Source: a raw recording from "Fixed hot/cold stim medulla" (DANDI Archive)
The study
The authors image live larval zebrafish while water flowing past them is warmed and cooled, and ask how neurons of the medulla represent hot and cold. Hindbrain planes were recorded one after another, each during its own run of the same roughly 18 min temperature sequence.

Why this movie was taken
It is one plane (index 6) of fish 62, 5 days post fertilisation, nac -/-; Elavl3-H2B:GCaMP6s, not chosen for what it shows. One grey panel, aimed at the medulla; neighbouring regions may be included. Each small spot is a neuronal nucleus, brighter when its neuron is active. Approximate temperatures: 24.7 °C to 47 s; cooling to 20.7 by 86 s; stepwise warming to 31.1 by 231 s; near 30.8 to 316 s; cooling to 21.1 by 427 s and 19.5 by 507 s; warming to 23.9 by 555 s and 29.9 by 672 s; near 30 to 764 s; cooling to 25.8 by 822 s and 20.4 by 932 s; near 20 to 976 s; warming to 26.2 by 1018 s; 26.9 at the end. Each frame averages 15 raw frames (6.3 s), hiding faster events. Pixels 0.893 µm. Contrast is fixed; motion and bleaching are uncorrected, so focal drift can alter which nuclei appear. The picture may be rotated or mirrored.

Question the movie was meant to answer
Does nuclear fluorescence change with water temperature in this plane, and if so where and when?

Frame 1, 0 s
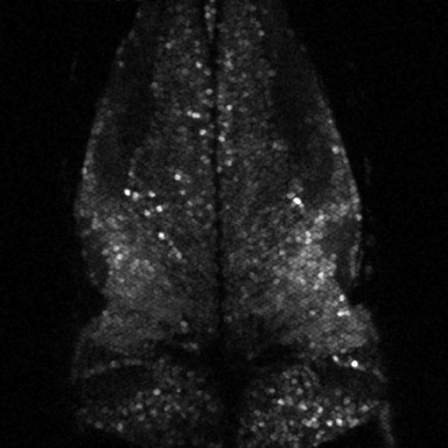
Neurons of a 5-day-old zebrafish hindbrain are seen in near-neutral water, about 24.7 °C, before any thermal challenge. The medulla's two halves flank the dark midline and taper toward the spinal cord; the denser cell sheet at the wide end is probably cerebellum, and the groups beyond the dark gap are probably midbrain tectum. The dark lateral strips of medulla are probably neuropil, since H2B confines GCaMP6s to nuclei and leaves axons and dendrites unlabelled.

In larval zebrafish, other work shows that trigeminal sensory neurons carry skin temperature into the hindbrain, where some neurons respond to heating, others to cooling, and some to the rate of change. These signals feed circuits that adjust swimming. Cooling, then warming, will test which nuclei here follow temperature. Nuclear calcium lags firing and decays over seconds, so the reporter shows sustained activity rather than spikes.

In this first view most medullary nuclei are dim, while a sparse set stands out: pairs beside the midline, and a lateral cluster more prominent on one side. The cerebellar flanks and tectum hold more bright nuclei. These cells may be tonically active or simply express more indicator; one frame cannot separate the two, show whether the brain is at rest, or show any temperature tuning yet.

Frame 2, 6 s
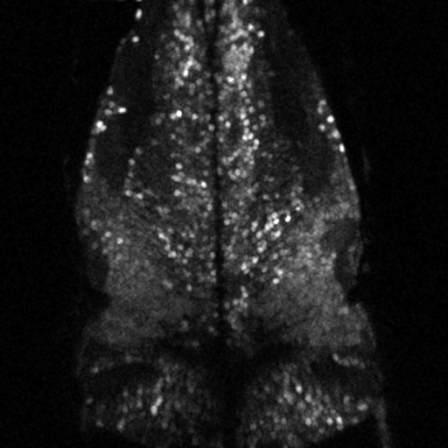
Many medullary neurons become active together while the water is still near 24.7 °C, so this surge cannot be a response to the imposed cooling or warming. H2B-GCaMP6s brightens in columns on both sides of the midline, more continuously on one side, in oblique rows toward the cerebellum, and in small groups along both lateral margins. A spontaneous swim or struggle, or arousal from the start of scanning, could recruit such a broad bilateral set. In other larval zebrafish work, hindbrain reticulospinal neurons are active around swims (PMC10545542), but this movie does not identify these cells or record behaviour.

Several bright nuclei on the cerebellar flanks fade, so the change is not a uniform gain in brightness. Some may be cells whose calcium is decaying. Tectal nuclei look streaked, suggesting that the fish moved; a focal shift probably explains part of the swap in visible nuclei.

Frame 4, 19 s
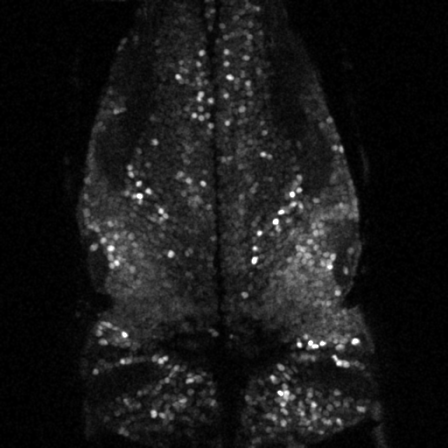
The broad medullary activity subsides within about 13 s, with the water still near 24.7 °C, so this change too is unrelated to imposed temperature. The paramedian columns thin out first: largely the same nuclei are still lit at 13 s but have lost about half their added brightness, while the lateral-margin clusters are still bright. Both are near their resting level by 19 s. Graded fading in place over seconds fits nuclear calcium clearing after a brief bout of firing, and supports real recruitment of these neurons at 6 s.

Other neurons brighten as these fade: paired nuclei beside the midline, oblique chains on both sides, the cerebellar flanks and, abruptly at 19 s, a bilateral band bordering the gap before the tectum. Some may be resuming tonic firing after being suppressed during the bout. Part of the exchange probably reflects the brain settling after a movement, since tectal nuclei are round again. The pattern of nuclei does not return to that of the first frame, however, so the brain has probably come to rest at a slightly different depth.

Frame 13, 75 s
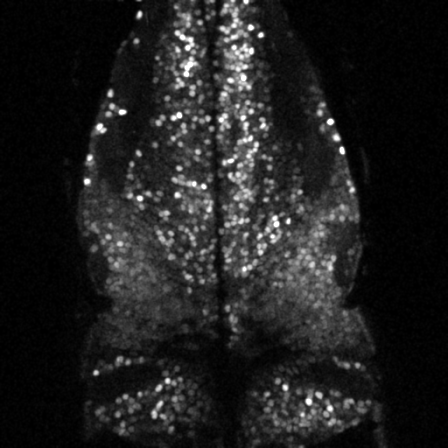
Many medullary neurons are recruited together between 63 and 75 s, during the first cooling, when the water is probably near 22-23 °C. H2B-GCaMP6s brightens in dense columns along both sides of the midline, more continuously on one side, and in small clusters on both lateral margins. The first 16 s of cooling brought little change there, so these neurons did not track temperature gradually. Cooling may have passed a threshold and triggered a swim or struggle, but largely the same column nuclei lit up in the 6 s surge at constant temperature, so one coincidence cannot establish cold tuning.

Tectal neurons behave differently: they brighten on both sides from about 50 s, soon after cooling starts, and one side has nearly doubled its mean signal by 75 s. This steadier rise is a better match to falling temperature.

Other neurons do not join: several previously bright nuclei in the oblique chains dim, perhaps through inhibition, while the cerebellar flanks change little. The band before the tectum had faded by 38 s, before cooling began.

Tissue outlines and the pattern of tectal nuclei stay in place, favouring real recruitment, though a small focal shift could add to the exchange of medullary nuclei.

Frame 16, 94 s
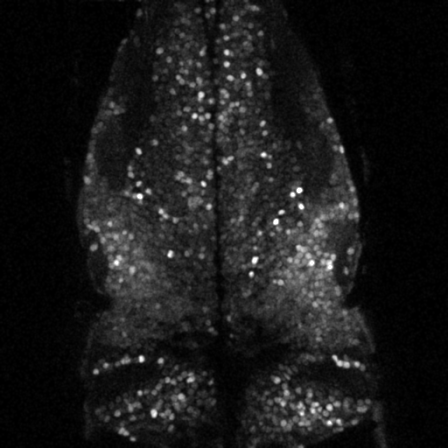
The medullary neurons recruited during cooling fall quiet over about 19 s, and the decline starts while the water is still near its coldest. They therefore do not simply report how cold it is. Between 75 and 82 s the fade is slight and clearest toward the cerebellum; the columns nearer the spinal cord and the lateral clusters are still bright, then collapse by 94 s. That steeper fall straddles the switch to warming at 86 s, so it fits either nuclear calcium clearing after a brief motor bout or cooling-sensitive drive ending. The similar fade after the 6 s surge, at constant temperature, favours the bout.

Individual nuclei dim in place while the arc beside the lateral neuropil persists, supporting calcium decay over focal drift.

Meanwhile, a few nuclei in the oblique chains and beside the midline regain brightness, and the cerebellar flanks are brighter from 88 s. This reciprocal pattern, now seen twice, suggests release from inhibition, though a small depth change could contribute. Early warming has not yet recruited a distinct population.

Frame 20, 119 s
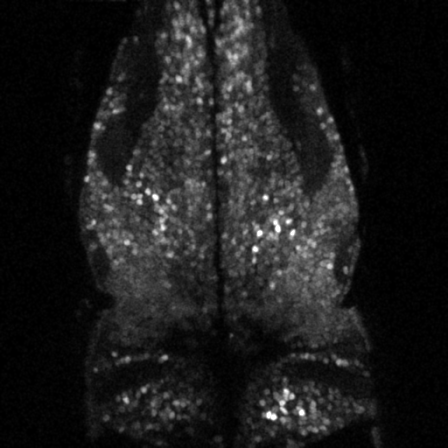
The medulla goes through another transient surge early in warming, with the water still cool, probably 22-23 °C. That is about the temperature at which cooling recruited the columns, so this surge shows that the direction of change is not decisive but cannot rule out a cool range that favours them. By 101 s nuclei beside the midline toward the spinal cord brighten, more continuously on one side. They remain raised at 107 s and are mostly dim by 113 s, as in a brief motor-related bout.

Tectal neurons that brightened during cooling dim in step with rewarming; those at the lateral edge of one lobe fall to about half their cold level by 113 s, consistent with cold-related drive.

The oblique chain on the side with the more continuous column gains active nuclei at 101 s, alongside the columns, and both chains are prominent by 113 s. This weakens the reciprocal inhibition suggested at 94 s. Their persistence could reflect warming drive, but one partial ramp cannot show that.

The renewed medullary brightness at 119 s is less trustworthy: the neuropil borders change shape, the lateral arc is largely lost and nuclei smear, so the fish probably moved and exposed another depth. A compact tectal cluster on one side brightens from 107 s and survives that shift, favouring real local activity, perhaps a spontaneous tectal assembly.

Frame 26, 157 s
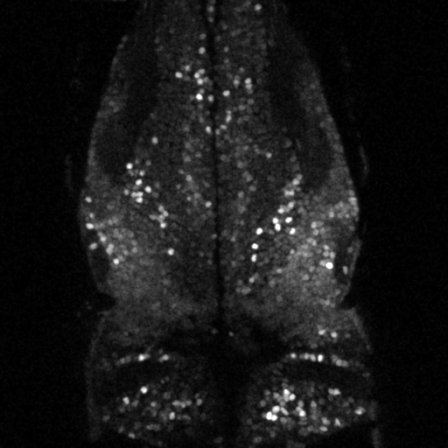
The medulla undergoes another brief surge at 138 s, while the water is holding near 24 °C, and settles by 151 s as warming resumes (probably about 26 °C by 157 s). Surges have now occurred twice at near-constant temperature as well as during cooling and warming, so a swim or struggle remains a better guess than a temperature code.

Motion accounts for part of this one. At 138 s the columns and lateral margins brighten just as the midline shifts and the oblique chain on one side nearly vanishes; the lit column nuclei only partly match those of the cooling surge. By 144 s the same chain nuclei are back and most column nuclei have dimmed. That swap is abrupt for slow nuclear GCaMP6s and suggests a brief depth change, weakening the reciprocal-inhibition idea from 94 s.

Between surges, a small paramedian group toward the spinal cord and both oblique chains stay active in the same nuclei, without clearly scaling with warming, as expected of tonic firing. One chain fills in toward the lateral neuropil by 132 s and stays so, making it a candidate for warmth drive, but recovered focus could also explain this. The one-sided tectal cluster persists too, so it is not a brief assembly event.

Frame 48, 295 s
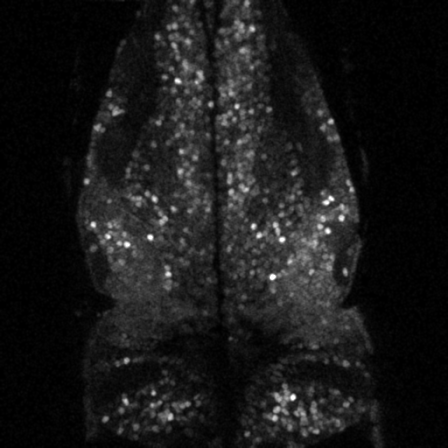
Medullary neurons beside the midline keep surging through late warming and the hot hold, but more weakly than before and without tracking heat. H2B-GCaMP6s rises in the columns toward the spinal cord at about 170 s and again at 195 s, near 28 °C, when largely the same nuclei light up as at 138 s. The columns are dim at 251 s, with water already near 31 °C, then moderately bright at 264-277 and 295 s together with the lateral-margin clusters. The hot-hold rises involve a mostly different set of nuclei. Repeated motor bouts could explain these events, but heat need not make bouts more frequent: in freely swimming larvae, bout frequency barely changes above 26 °C (PMC8456632).

The oblique chains are strong at 226-251 s, around the end of warming, thin out by 277 s, flare at 289 s and are largely lost at 295 s, all in unchanged heat. Loss of that size within 6 s is too fast for ordinary nuclear-calcium decay, so the chains and columns are probably exchanged partly by a brain moving between depths. Nuclei also smear at 226 s, and later the band before the tectum fades as different flank nuclei appear. Sustained warmth drive of the chains, proposed at 157 s, is neither supported nor excluded.

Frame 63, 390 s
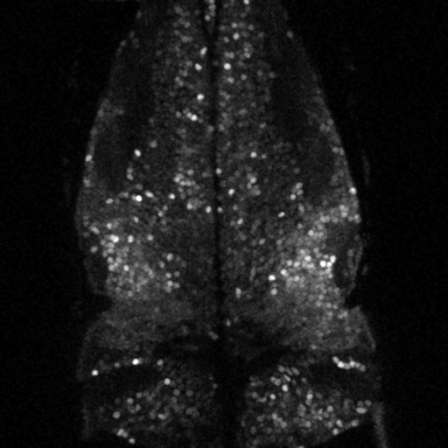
The oblique-chain neurons appear strongly once more late in the hot hold and are lost as the water cools, which keeps warmth drive possible but does not establish it. Both chains are faint at 302-308 s, bright at 314-321 s, near 31 °C, while the paramedian columns are dim, and dim again from 327 s. One is largely lost by 339 s, while the other fades in place and keeps only its outer nuclei by 358 s. Their near-doubling within 6 s in steady heat is abrupt for nuclear GCaMP6s, so a depth change probably brought them into view.

The columns rise again in small surges at 327 and about 365 s, then thin to scattered nuclei by 390 s, with water probably near 24 °C.

Cerebellar-flank neurons brighten on both sides as the water cools, slowly from about 365 s and clearly from 377 s. By 390 s their mean signal is about a third above its hot-hold level, a gradual change that follows the falling temperature better than the surges do. However, tectal nuclei change pattern from 358 s and the midline opens toward the spinal cord, so slow depth drift probably contributes to the flanks' gain and the later losses. Warming again should test the chains, if they remain in plane.

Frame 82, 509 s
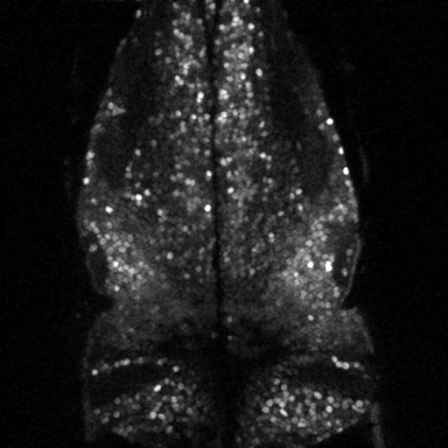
Three groups now stay raised through the cold: the paramedian columns, the cerebellar flanks and the tectum. Many column nuclei brighten by 402 s, with water probably near 23 °C, close to where the first cooling recruited them, and largely the same nuclei as then. Several remain bright at successive moments to 490 s, and at 509 s the columns toward the spinal cord are still strong, more continuously on one side. Small groups on the lateral margins rise with them. A single motor bout would not last this long. Repeated cold-evoked bouts remain possible, although freely swimming larvae swim less often as water cools below 26 °C (PMC8456632).

Cerebellar-flank neurons peak around 427 s, as fast cooling ends, with a mean signal about 45 to 85% above the hot hold. They partly dim by 465 s, then hold a lower but raised level to 509 s, as expected of a cooling response with a sustained cold component. Tectal neurons at the lateral edge of one lobe nearly double by 427 s and decline only slightly afterwards.

The oblique chains stay sparse. Because tectal nuclei and the band before the tectum fill in, depth drift probably adds to these changes; its share cannot be set from one plane. Rewarming should test whether all three groups switch off.

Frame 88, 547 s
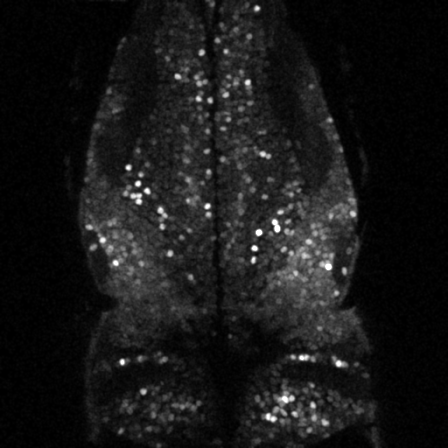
Rewarming switches off the cold-active groups and brings up both oblique chains. The paramedian columns stay active in waves for about 30 s of warming, dipping at 515 and 528 s and recovering by 534-540 s. Most then dim by 547 s, along with the lateral-margin clusters, at probably about 23 °C. That is near the temperature at which both coolings recruited them, as a cold threshold would predict. The columns' activity in the hot hold involved mostly other nuclei, so it does not count strongly against cold drive of this set.

Tectal neurons at the lateral edge of one lobe fall to about half their cold level by 541 s, and the cerebellar flanks dim from about 522 s, while the water is still only 21-22 °C. Both groups have now risen in cold and fallen on rewarming twice.

The chains do not simply ramp with warmth. Outer nuclei on one side brighten by 515 s, while the water is still near 20 °C, fade at 534-540 s, then return strongly. That dip accompanies the column rebound and resembles 138 s, so a brief depth change probably sharpens the swap. The opposite chain's cluster near the cerebellum brightens at 540 s and persists, favouring real recruitment. A one-sided tectal cluster brightens from 534 s, recalling the first warming.

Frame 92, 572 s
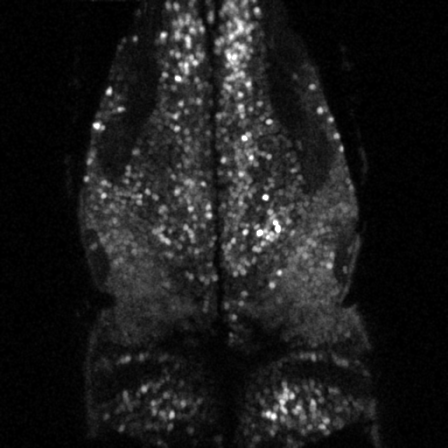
Medullary activity holds steady through 18 s of rewarming, then changes abruptly. From 547 to 565 s the same chain nuclei stay bright and the columns stay quiet as the water reaches about 24 °C, so the chains are persistently active but do not visibly ramp with warmth.

By 572 s, with the water only drifting near 24 °C, both columns toward the spinal cord brighten densely with the lateral-margin clusters. A swim or struggle is a likely trigger, though behaviour was not recorded. The lit nuclei closely match the 138 and 195 s surges but only partly match the columns that were active in the cold. This surge therefore says little against a cold threshold for that other set.

A depth change contributes: one chain's bright outer nuclei vanish within 6 s, too fast for ordinary nuclear-calcium decay, while the cerebellar flanks and the band before the tectum dim, the neuropil borders shift and tectal nuclei elongate. A cluster in the opposite chain survives. The two column sets may therefore be partly two depths of one population rather than two separate ensembles.

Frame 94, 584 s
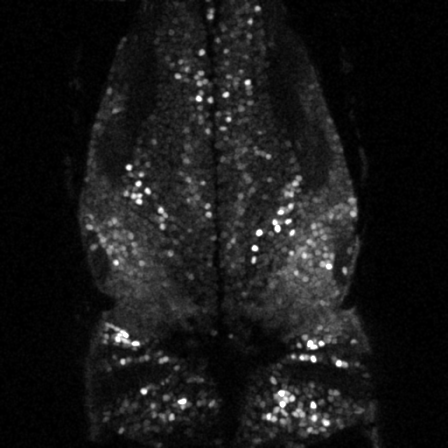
The brief medullary surge ends within about 12 s while the water stays near 24 °C, so it reflects a transient event rather than a maintained warm response. The paramedian columns are partly dimmed at 578 s and mostly quiet by 584 s, along with the lateral-margin clusters. That graded fade fits nuclear calcium clearing after a swim or struggle.

The oblique chains come back faster. Outer nuclei on the side that lost them reappear at 578 s, while the opposite chain's cluster stays bright throughout. With the cerebellar flanks returning too, this probably shows the brain settling back to its earlier depth, with the chain neurons active all along rather than newly driven by warmth.

A new event begins as the surge ends. Neurons at the two lateral ends of the band bordering the gap before the tectum light up, first on one side at 578 s, then on both by 584 s, when their mean signal is about double that before the surge. Returning focus cannot explain a rise well above the earlier level. A similar bilateral flare followed the 6 s surge at 19 s, also near 24.7 °C, so it may be a delayed response linked to the same kind of bout. Tectal neurons brighten with it.

A few nuclei beside the midline toward the spinal cord brighten by 584 s, resembling the sparse group active between earlier surges.

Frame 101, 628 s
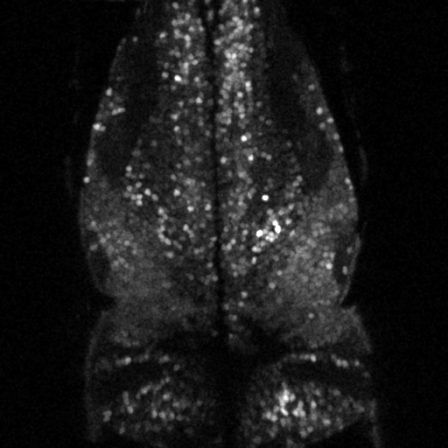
The medullary columns surge repeatedly while the water hardly changes, drifting from about 24.3 to 25 °C, so these surges need no thermal trigger. Column and lateral-margin nuclei are bright at 591-597 s, quiet at 603 s, partly raised at 609-616 s, and bright again by 628 s. Recurrent swims or struggles could explain this.

However, the near-complete collapse by 603 s is abrupt for nuclear GCaMP6s, and both full surges reveal the same extra nuclei beside the midline while one chain's outer nuclei dim. The nuclei closely match those of the 572 s surge. The brain therefore probably switches between two depths, perhaps because the fish moves, so the fade at 584 s may owe less to calcium clearing than it seemed. The chains recover at 603 and 622 s without visibly ramping.

The band before the tectum behaves differently. Clusters at both of its lateral ends peak at 603 s, at about 2.5 times their level before the surges, then fade stepwise to near that level by 628 s. Neighbouring tectal rows and chains remain in place at 603 and 622 s, favouring a real episode of bilateral activity lasting some 45 s. Together with the flare at 19 s, it has now occurred twice near 24-25 °C without an imposed ramp.

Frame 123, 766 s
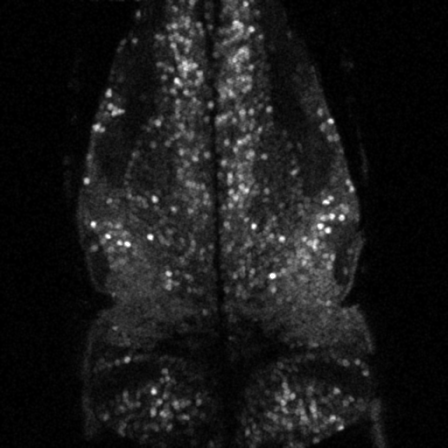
Both medullary groups switch activity within the hot phase, so steady heat alone sets neither. The paramedian columns quiet by 641 s, as warming resumes near 26 °C, leaving mainly small groups toward the spinal cord. In the hold, both oblique chains are strongest at 722-729 s, recalling their late-heat peak at 314 s and keeping warmth-related drive possible. However, both are reduced at 697 s, and both thin at 741 s and are mostly gone by 766 s, only about 2 s after cooling starts.

Meanwhile the columns and lateral-margin clusters brighten, and the lit nuclei closely match those of the first hold. A reproducible hot-hold set is therefore visible, whether through repeated bouts or a depth that the brain reaches in heat. Sharp nuclei in the cerebellar-flank region become prominent from 741 s, before cooling. Several of these also lit up at 295 s, together with the columns, and are not the cold-active flank population, whose overall signal is near its lowest in this hold.

The one-sided tectal cluster, bright through 735 s, fades by 766 s while tectal nuclei rearrange and the band before the tectum thins. Depth change therefore probably contributes to this switch, leaving thermal tuning of chains and columns unresolved.

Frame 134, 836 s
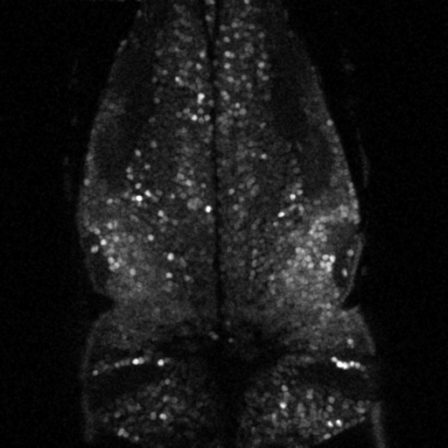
Medullary neurons fire in transient surges through early cooling, from about 30 to 25 °C, instead of following the falling temperature. The paramedian columns quiet by 779 s. At 792 s nuclei brighten across almost the whole medulla, including cells between columns and chains, and this is mostly gone by 804 s. A smaller surge in the columns toward the spinal cord and the lateral margins peaks at 817-823 s, near 26 °C, and fades by 836 s. Its nuclei match the set active in the two earlier cold phases, not the hot-hold set of 766 s. Swims or struggles are likely triggers, but both surges hide a distinctive nuclear group beside the midline that returns in place afterwards, so depth shifts contribute.

Both oblique chains are active again at 779 s and still present, more sparsely, at 836 s. Their loss at 766 s was therefore probably mostly depth change, and their presence near 25 °C weakens sustained-warmth drive.

Cerebellar-flank neurons brighten from 804 s, most by 836 s, when their mean signal is about 15% above the hot hold, recalling the start of the previous cooling. Tectal neurons do not yet rise and even dim on both sides, unlike in deep cold. The band before the tectum strengthens too, so a shared depth drift remains possible.

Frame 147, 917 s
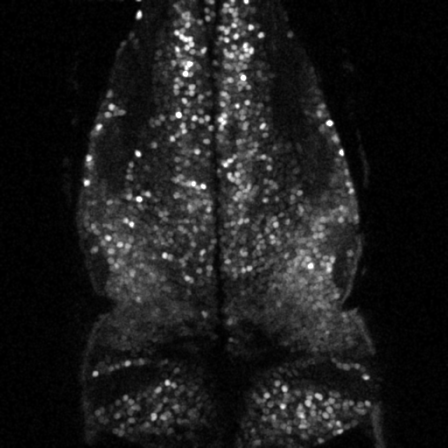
Medullary neurons are recruited en masse late in the third cooling, between 905 and 917 s, as the water falls from about 22.5 to 21.5 °C. H2B-GCaMP6s rises strongly in both paramedian columns toward the spinal cord, the lateral-margin clusters and scattered cells toward the cerebellum. The earlier coolings recruited largely the same nuclei near 22-23 °C, so cold below that point may drive them or trigger a vigorous swim or struggle. However, a smaller surge of the same set at 848 s, near 25 °C, is gone by 861 s, and the columns stay sparse through 905 s, arguing against graded cold coding.

Tectal neurons behave more like thermometers: they brighten steadily on both sides from about 880 s, most clearly on one side, as the water drops below about 24 °C. Cerebellar-flank neurons rise slightly over the same period and keep a raised mean signal at 917 s, although some of their brightest nuclei fade.

The tectal pattern stays in place through the large surge, and some outer nuclei of one chain stay bright, favouring real recruitment. Other paramedian nuclei vanish and the band before the tectum dims, so a small depth shift probably contributes.

Both oblique chains are clearly active at 880 s, near 24 °C, and one remains strong at 905 s, which weakens the warmth drive considered at 390 s.

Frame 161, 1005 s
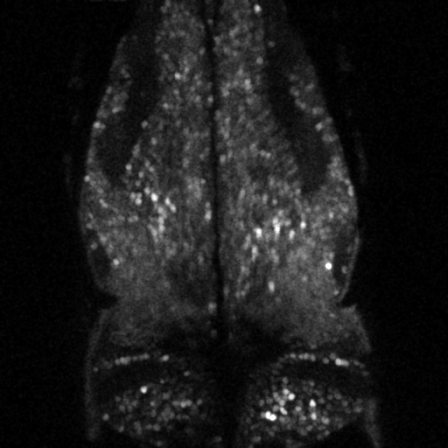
Paramedian neurons remain active through the cold hold near 20 °C, as in the second cooling, strengthening cold-related drive over a single brief bout. After the 917 s surge, largely the same nuclei stay bright in both columns to 967 s. They dip at 974 s and recover by 980-999 s. That recovery comes after rewarming begins, but the water is still only about 20-22 °C, so it is compatible with cold drive.

Cerebellar-flank neurons brighten by 923-930 s, more on one side, and tectal neurons reach their peak by about 942 s. Both stay raised to 974 s, then fall from 980 s and are near their warm-water level by 993-999 s, although the water has warmed only a degree or two. Cold drive that ends as soon as cooling reverses would fit; the columns keep their nuclear pattern at 993 s, so a shift of the whole plane is not the only explanation, though some depth change near the midline contributes. Oblique-chain nuclei remain bright in the cold, further weakening warmth drive.

By 1005 s, near 24 °C, the lateral neuropil widens and nuclei smear throughout the medulla. The fish probably moved, possibly in a struggle, so the columns' apparent collapse cannot be read as silencing.

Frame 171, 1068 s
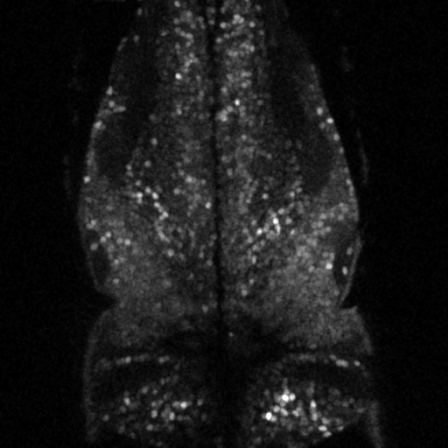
The groups that were active in the cold are quiet in warm water, near 26 °C, until a weak medullary surge at the end. From 1018 to 1055 s the paramedian columns stay at their lowest level, apart from the small group beside the midline. The cerebellar flanks and lateral tectum have returned close to their hot-hold brightness; only a few flank nuclei, more on one side, remain bright. This is the third rewarming after which cold-active tissue falls dim. Both oblique chains are bright in largely the same nuclei, so the collapse at 1005 s was partly motion, but the columns' silence is now genuine.

At 1068 s both columns toward the spinal cord and the lateral-margin clusters brighten together, at less than half the added signal of the strongest surges, probably around a swim or struggle. The water has dipped to about 25.5 °C and is rewarming to 26.9 °C, but surges at 6 and 138 s came without such a change, so a thermal trigger is not needed. The chains dim and the midline group changes, so depth shift again contributes.

Some chain nuclei fade gradually from 1037 s, possibly as tonic firing falls. The one-sided tectal cluster is bright again, as after the earlier rewarmings. Cold remains the most consistent influence on columns, flanks and tectum, with uncorrected depth change as the main reservation.

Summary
Neurons in this plane showed two kinds of activity: brief population surges that often ignored temperature, and slower changes that followed cold. Paramedian columns and lateral-margin clusters surged together at 6 and 138 s (near-constant temperature), 75 and 911-917 s (cooling), 195 s (warming) and repeatedly at 572-628 s, when the water only drifted near 24-25 °C. They also stayed active through the second and third cold phases (about 402-509 and 917-999 s). Swims or struggles probably drove many surges; behaviour was not recorded.

Cerebellar-flank and tectal neurons changed more gradually. The flanks peaked in each cold phase (about 88, 427 and 936 s) and fell on each rewarming; tectal neurons, most clearly at the lateral edge of one lobe, did likewise. Oblique-chain neurons stayed active for tens of seconds in heat (314, 722 s), near neutral (547-565, 1018-1055 s) and in cooling water (880 s), as in tonic firing. Movement and depth shifts exchanged the visible nuclei and exaggerated several switches.

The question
Yes, with a reservation about depth. About a third of nuclear sites (186 of 532) were at least 1.5 times brighter in all three cold phases than in both hot holds; only 32 showed the reverse, no more than expected when the record is shifted against temperature (14 and 42, respectively). Mean flank signal correlated inversely with temperature (r about -0.8), rising 45 to 85% between the first hot hold and the second cooling; lateral tectum nearly doubled. The columns responded more like a threshold, joining below about 22-23 °C in all three coolings, but the same nuclei also surged at 6 and 823 s. No group tracked warmth reliably, and warmth drive of the chains failed repetition.

The diffuse cell sheet was itself some 15 to 25% brighter in cold, so part of the change may be optical or due to the indicator. The imaged depth also shifted with temperature. Nuclei nevertheless brightened largely in place during the third cooling, and two other planes of this fish showed the same cold bias. A plane from another fish showed the opposite, so this is evidence of cold-related activity here, not of a general code, and single-neuron tuning remains unproven.

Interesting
1. Columns and lateral margins rise and fall together (r about 0.9), but in at least three recurring sets of nuclei: one in cold phases and at 6 and 823 s, one in the 138, 195 and 572-628 s surges, one in both hot holds. They may be distinct ensembles sharing a motor or arousal drive. Confidence is high for co-fluctuation and low for separate ensembles, because the brain may alternate between depths. Freely swimming larvae swim less often as water cools from 26 to 18 °C (PMC8456632), so more swimming is not an obvious cause of cold-phase activity. Tail recording with volumetric imaging and an activity-independent nuclear marker would test this.

2. Neurons at both lateral ends of the band before the tectum flare after surges, at 19-25 s and for some 45 s at 578-622 s, both near 24-25 °C. This may be a delayed bout-linked or spontaneous bilateral assembly. Confidence is moderate that it is activity, since the rise exceeds earlier levels, and low for its cause. Longer constant-temperature recordings with behaviour would help.

3. Oblique-chain neurons form bilateral rows that stay active between surges and may be a tonic population, perhaps in a hindbrain transmitter stripe. Confidence is moderate for persistence, low for identity. Registration to a brain atlas with transmitter reporters would help.

4. A one-sided tectal cluster recurs in nearly the same place at 119, 572 and 1068 s and is lost in cold. It could be a reusable spontaneous assembly, but a tilted brain returning to one depth could also explain it. Confidence is low; volumetric imaging in darkness would separate these.

